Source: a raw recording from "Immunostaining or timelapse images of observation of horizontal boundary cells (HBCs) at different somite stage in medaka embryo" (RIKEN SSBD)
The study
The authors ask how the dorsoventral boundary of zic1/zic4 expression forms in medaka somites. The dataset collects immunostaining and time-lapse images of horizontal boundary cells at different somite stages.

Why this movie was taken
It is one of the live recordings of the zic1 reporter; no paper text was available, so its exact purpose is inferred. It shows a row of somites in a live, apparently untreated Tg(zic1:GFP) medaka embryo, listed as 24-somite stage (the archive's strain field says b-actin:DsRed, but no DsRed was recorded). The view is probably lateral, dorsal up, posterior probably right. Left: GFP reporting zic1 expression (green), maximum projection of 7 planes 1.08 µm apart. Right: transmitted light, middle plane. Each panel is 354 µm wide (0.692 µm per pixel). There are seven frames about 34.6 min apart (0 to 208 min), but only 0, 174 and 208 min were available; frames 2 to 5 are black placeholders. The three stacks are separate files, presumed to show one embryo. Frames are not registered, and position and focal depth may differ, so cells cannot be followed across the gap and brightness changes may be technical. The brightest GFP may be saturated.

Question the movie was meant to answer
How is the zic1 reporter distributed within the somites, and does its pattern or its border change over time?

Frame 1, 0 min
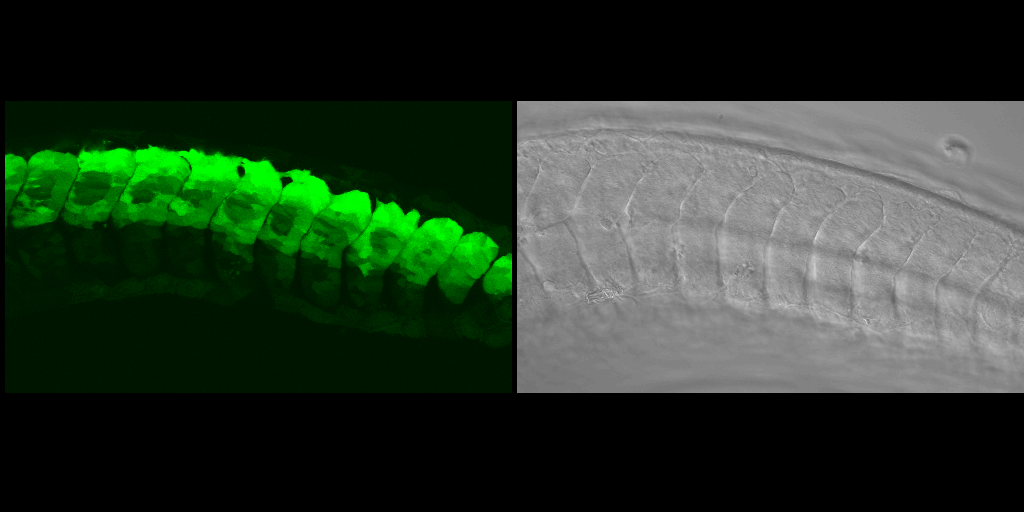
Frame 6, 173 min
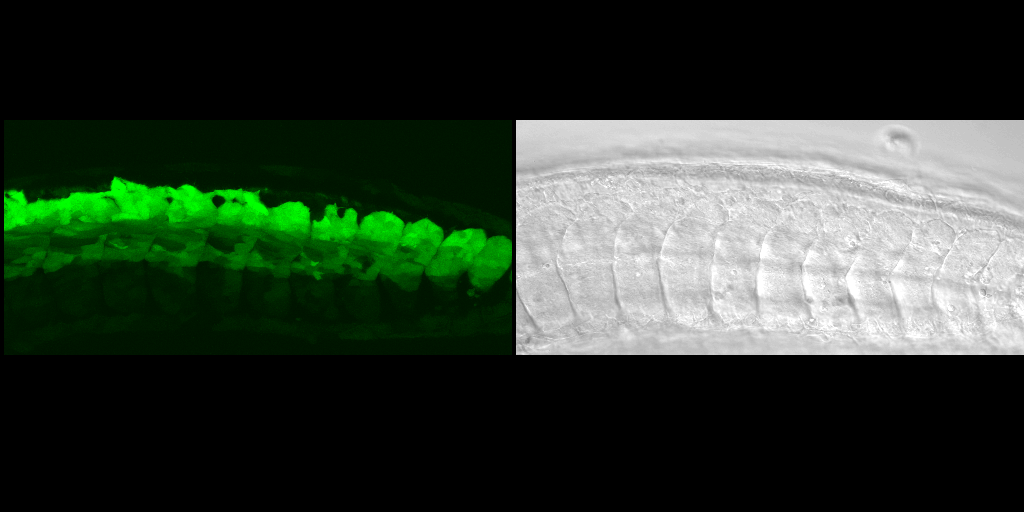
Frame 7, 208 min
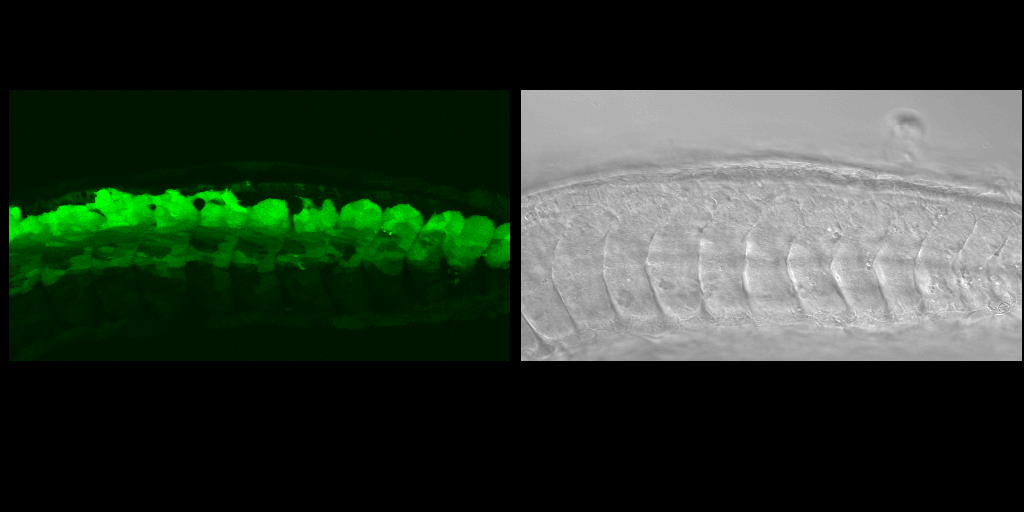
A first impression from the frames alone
The reporter-poor core is biased to one end of each somite, suggesting anterior-posterior polarity within the dorsal zic1 domain. At 173 and 208 min the darkest cells sit just behind an intersomitic cleft, and brighter cells fill the other end of the same somite, next to the following cleft. The order repeats over about three somites and holds in both late frames. If posterior is right, the dark cells are anterior. At 0 min the dim cores of these somites look more central, ringed by brighter cells, so the bias may have developed during the gap. One somite also shows a darker anterior and lighter posterior part in its faint ventral half. The notes describe dimming only by dorsoventral level and somite age. In other teleost work the anterior and posterior somite halves differ in fate, and the anterior border contributes external or dermomyotome cells. A plausible guess is that cells from one half differentiate first and lose or dilute the reporter. A slanted cleft projected over several planes could also create this asymmetry.

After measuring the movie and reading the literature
Dim zic1 reporter cells sit anteriorly in somites
In one live medaka embryo, the cells with least zic1 reporter in the upper part of each body segment lay towards the head end in 8 or 9 of 9 segments per frame, which may only reflect a thin image slice passing through different tissue layers.

First, what could not be tested: depth, cell identity, the other flank and a second embryo. The movie is a maximum projection of a thin slab, and slanted clefts, curvature or tilt could produce the pattern described here. Everything below concerns one embryo.

Below the very bright dorsal cap of each somite lies a dimmer band of zic1 reporter. The dimmest cells there tend to sit just behind a cleft, with brighter blocky cells before the next. Left is very probably anterior, because cleft chevrons point left. In nine straightened somites per frame, the darkest fifth of pixels is centred anteriorly in 9/9, 8/9 and 8/9 at 0, 174 and 208 min; windows shifted by half a somite give only 2/8, 3/8 and 2/8. The position is thus tied to clefts and survives simulated tracing error. At 208 min the test across somites is not significant (p 0.13), because the youngest somite reverses. The comparison of mean brightness between halves is weaker: 6/9, 6/9 and 7/9 after detrending, none significant, and at 0 min its half-shift reversal is only 4/8.

Timing is mixed. The dark core is already anterior at 0 min, so that bias did not arise in the gap. Yet among seven provisionally matched somites the bright rim anterior to the core dims relative to the posterior end in 5/7 by 174 min (p 0.08) and 6/7 by 208 min (p 0.03, uncorrected). Change of focus could do this.

The faint ventral half is also darker anteriorly, in 3/4, 5/6 and 6/6 measured somites. This is more than the one somite first noted, and it counts against a cause specific to dorsal zic1.

My leading explanation, about even odds, is layering: myotome exposed in front, dermomyotome-like cells behind. Medaka dermomyotome is a one-cell sheet around the myotome. In zebrafish, anterior border cells move laterally and posteriorly as fast-muscle precursors move medially and anteriorly, and trout lateral fibres come from a posterior lip. Tissue identity here is inferred. Pure slice geometry is the main rival, at about a third; a true difference among equal cells is about one in ten.

The nearest work opened is that zebrafish review (PMC6632013). The medaka paper with the same line (PMC9075960) reports no such bias in the passages read. The source article could not be read. What remains new is small: a cleft-locked position of dim reporter cells in one medaka embryo.

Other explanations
1) Pure geometry: slanted clefts, body curvature or flank tilt make the slab and maximum projection sample different depths in an otherwise symmetric somite; about 35%, raised because the ventral half shares the bias (3/4, 5/6, 6/6). Against: cell-sized steps and sharp cell outlines, though a slice crossing two layers would also give these; transmitted light is flat (within 0.09 log2) but does not test depth.
2) True anterior-posterior difference in reporter among cells of equal depth and type, by transcription or GFP dilution; about 10%. For: cleft-locked. Against: nothing here separates it from 1 or from layering.
3) Chance mosaic brightness of cells; about 5%. For: three somites dominate the half-mean ratio and matched somites keep their own ratio (r 0.85, 0.72). Against: 9/9 anterior at 0 min.
4) Row-wide brightness trend, saturation or lighting as sole cause: largely excluded for the dark-cell position by cleft-locking, and by detrending at 0 min (9/9), less firmly later (8/9, 7/9).

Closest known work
Nearest opened: PMC6632013 (Keenan and Currie 2019, passages read), a review: in zebrafish whole-somite rotation, anterior border cells move laterally and posteriorly and fast-fibre precursors medially and anteriorly; trout lateral fast fibres come from a posterior dermomyotome lip. Same: muscle precursors anterior, progenitors posterior. Differs: other species, lineage tracing, no zic1 reporter. Left as new: only that a medaka zic1 reporter shows such a bias in one embryo.
PMC9075960 (Heilig et al. 2022, passages read): same medaka reporter line and stage, dermomyotome protrusions; no within-somite anterior-posterior bias in the passages read.
PMC5667637 (passages read): zebrafish pax7a:GFP cells enter the myotome from the posterior myoseptum, and GFP dilutes in a forming fibre; later stage, other reporter.
PMC2908108 (not opened, abstract start): chick zic1-3 in dorsal somites.

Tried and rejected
Half-mean ratio as the main test: right direction but not significant once detrended (6/9, 6/9, 7/9); the undetrended p 0.02 at 174 min is not relied on. Onset of the dark-core bias in the gap: rejected (9/9 already anterior at 0 min). Saturation and lighting as sole cause: rejected. Corrections made: background was not subtracted in checks at 0 min, nor properly at 174 min in a check, because the sampled rows lay in or across the black border; a check repeats the matched-somite, ventral and step measurements with in-panel background and replaces those numbers. My earlier statement that onset had no support was too strong, since the anterior rim does dim in 6/7 matched somites by 208 min.

